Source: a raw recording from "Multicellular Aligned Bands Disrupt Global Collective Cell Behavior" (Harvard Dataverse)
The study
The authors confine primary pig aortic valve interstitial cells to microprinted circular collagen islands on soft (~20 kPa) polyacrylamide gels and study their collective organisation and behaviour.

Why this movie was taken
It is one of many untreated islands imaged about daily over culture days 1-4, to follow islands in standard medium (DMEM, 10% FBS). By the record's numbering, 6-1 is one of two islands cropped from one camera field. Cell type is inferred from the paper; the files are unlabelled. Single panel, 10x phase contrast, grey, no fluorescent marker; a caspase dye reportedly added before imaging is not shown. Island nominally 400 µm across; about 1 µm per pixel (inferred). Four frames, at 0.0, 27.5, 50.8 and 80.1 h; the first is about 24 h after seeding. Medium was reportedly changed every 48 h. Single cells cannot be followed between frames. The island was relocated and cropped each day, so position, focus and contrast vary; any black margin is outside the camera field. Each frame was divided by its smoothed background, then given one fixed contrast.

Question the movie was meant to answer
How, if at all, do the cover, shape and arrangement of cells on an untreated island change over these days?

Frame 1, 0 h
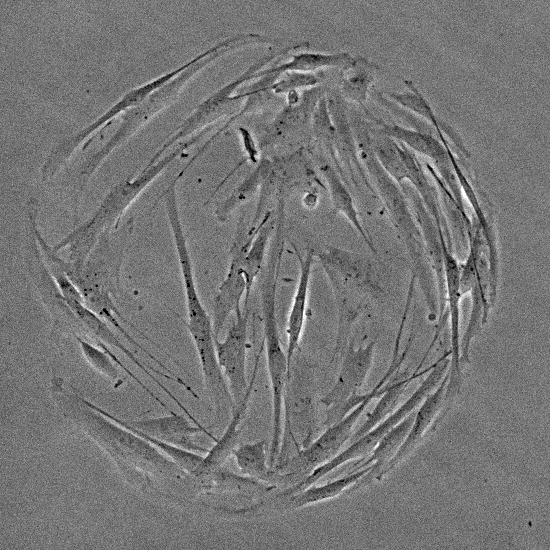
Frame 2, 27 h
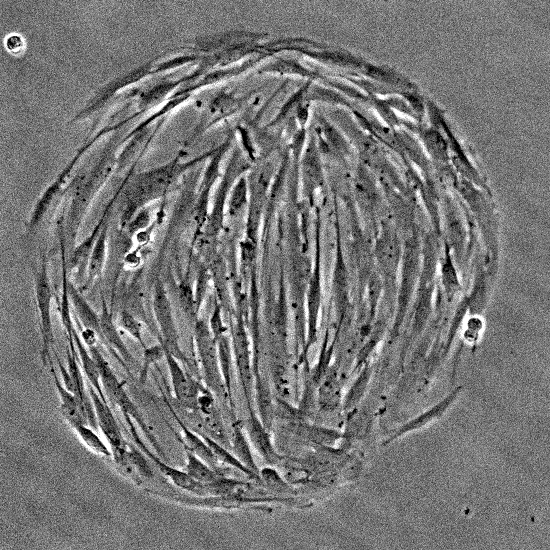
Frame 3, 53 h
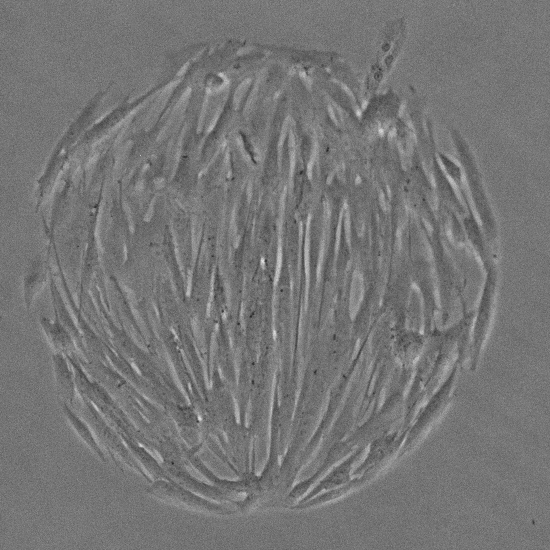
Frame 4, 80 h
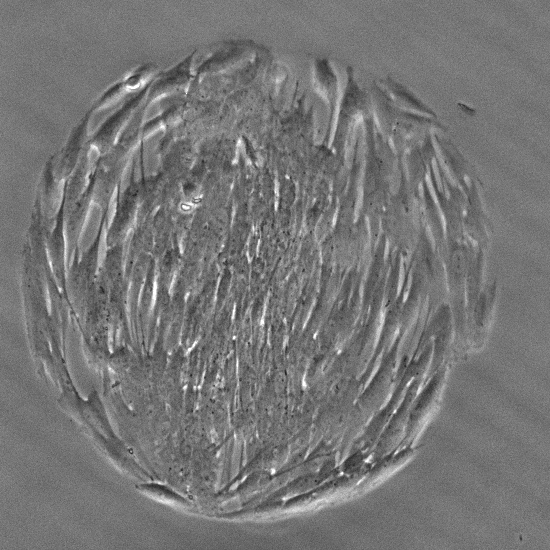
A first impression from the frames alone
Sparse founder cells already mark both future poles, not only the axis. At 0 h, with large gaps still open, interior cells fan from a place just inside the upper border, and oblique cells from both sides point toward a place near the lower border. The crowded bundle at 27 h narrows close to these same two places, judged against the fixed dark mark, and at 53 h the foci lie on the nearby border. Spindle cells that align with neighbours in a disc are expected to form two foci, but that does not explain where they form. Inference: the first spread cells act as a template that daughters and late spreaders copy, so pole position is remembered through the filling phase. Chance agreement is possible in one island.

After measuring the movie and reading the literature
Cell pattern's two poles are set early
On one of four round patches of pig heart-valve cells, the two points where the cells converge were already in place on the first day, before the patch was full, and kept their direction for about two more days; the other three patches turned by 20 to 30 degrees over the same time.

Valve interstitial cells are spindle-shaped and line up with neighbours and with the island edge. On a disc that forces two points where the pattern converges, and a perfect circle does not say where. The reader asked whether the first cells already mark those points and whether later cells copy them.

First, what speaks against the wider claim. In 1 of 4 islands (6-1) the axis held to 1° from day 1 to day 3; the other three turned by 22-30°. An island's later axis matched its own day-1 axis only 8th and 5th best among 24 pairings, though whole fields did better, 2nd and 3rd. The other islands were fuller on day 1 (0.83-0.95 inner cover against 0.80), one only slightly. Copying by daughters cannot be tested: cells cannot be followed, and there is no ablation or matrix stain.

What is seen in 6-1 is solid. Fitted foci lie at 0.72 R (top) and 0.80 R (bottom) at 0 h, axis 93°; at 0.72 and 0.77 R at 27 h, axis 92°; and at 1.00 and 0.89 R at 53 h, axis 92°. By 80 h the axis is 102°. The bootstrap axis error is 1-3°. Centre alone, outer zone alone and covered pixels alone give nearly the same 0 h pair. Could the processing have made it? Dish landmarks exclude rotation above 1° in frames 1-3, and moving outlines or changing smoothing and weighting alters the axis by about 1°. Cropping and contrast scaling should not turn orientations. Choosing this island after looking could flatter the match.

Two corrections apply. The island is not very sparse at 0 h: cells cover up to about 80% inside. And direction persists rather than place: foci move about 10-20 px by 27 h and about 40-70 px more by 53 h, mostly outward.

My reading (inference) is that 6-1 was already an ordinary bipolar arrangement with holes, which then filled by neighbour alignment. Its early foci are not far from the calculated 0.669 R minimum, but the later ones are not. Direction is not locked even with foci far apart: 10°, 15° and 22° turns occurred in three islands from day 3 to 4. Larger turns go with closer foci (12 intervals, Spearman -0.63), but this weakens to -0.40 without 27-2 and is partly built into the measure.

The source paper could not be opened; its record does not mention pole position. The nearest opened work is disc theory, where final foci depend on the start, and myoblast defect memory through matrix. Left as new is one valve-cell island keeping its axis while filling.

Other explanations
1. Founders are a specific template copied by daughters and late spreaders (about 15%). For: the 0 h field predicts 27 and 53 h in 6-1 (1 of 4 islands). Against: 3 of 4 turned 22-30°; cover is already up to about 80%. Copying itself untested.

2. A lasting external cue (dark mark, island shape, laid-down matrix) sets the axis at both times (about 12%). For: the mark is about 60 px from the upper focus at 0 h and a spread cell touches it; in the elliptical island 12-2 the axis turns 76, 51, 45, 23 toward its long axis. Against: 6-1 is nearly round on hand outlines (232 by 237 px) and nothing comparable is seen at the lower focus. Matrix untested.

3. Chance agreement in an island selected after looking (about 7%). Two random axes agree within 2° about 2% of the time; with four islands, one good match is less surprising.

4. Artefact of crop, rotation, contrast, outline or excerpting (about 1%). Rotation under 1° in frames 1-3; outline, smoothing and weighting change the axis by about 1°. Background division and fixed contrast should not rotate orientations (inference).

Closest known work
Nearest opened: PMC8767198, theory for spindle cells in a disc, reviewing Duclos et al.: two +1/2 foci, energy minimum 0.669 R, final collinear positions depend on asymmetric starting foci. Same: geometry and dependence on the start. Differs: calculation only, no filling phase, no valve cells.

PMC13594122 (opened): in primary myoblasts matrix remodelling stabilises defects and reseeded cells rebuild them on the stripped matrix. Same: orientation passed to later cells. Differs: unconfined differentiating myoblasts, matrix tested directly.

PMC10372565 (opened): fibroblasts on ridged +1/-1 patterns; modelled daughters inherit the parent's orientation. Same: the proposed copying rule. Differs: a model assumption on an imposed pattern.

PMC8478414 (opened): rat fibroblasts on 344 µm discs, 24-48 h, become radial at the border. Same: format. Differs: end state; no axis persistence in the passages read.

Duclos 2017 itself was not opened.

Left as new: only that one valve-cell island kept the axis of its foci within about 1° from incomplete to full cover.

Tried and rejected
Automatic outlines were inaccurate; hand outlines replaced them and were jittered. The first cover measure saturated at 0.97; a finer one reads 0.13 in a visible gap and 0.99 on cells. Dish rotation, rim-only origin of the foci, empty gaps, contrast weighting and smoothing were tested and do not explain 6-1. A founder rule across islands failed the axis shuffle. My earlier statement that the direction settles once foci separate was withdrawn: 12-2 and 27-2 turned 22° and 15° after separating, although 12-2's day-4 frame is torn with poor contrast. Neighbour island 6-2 was not offered.

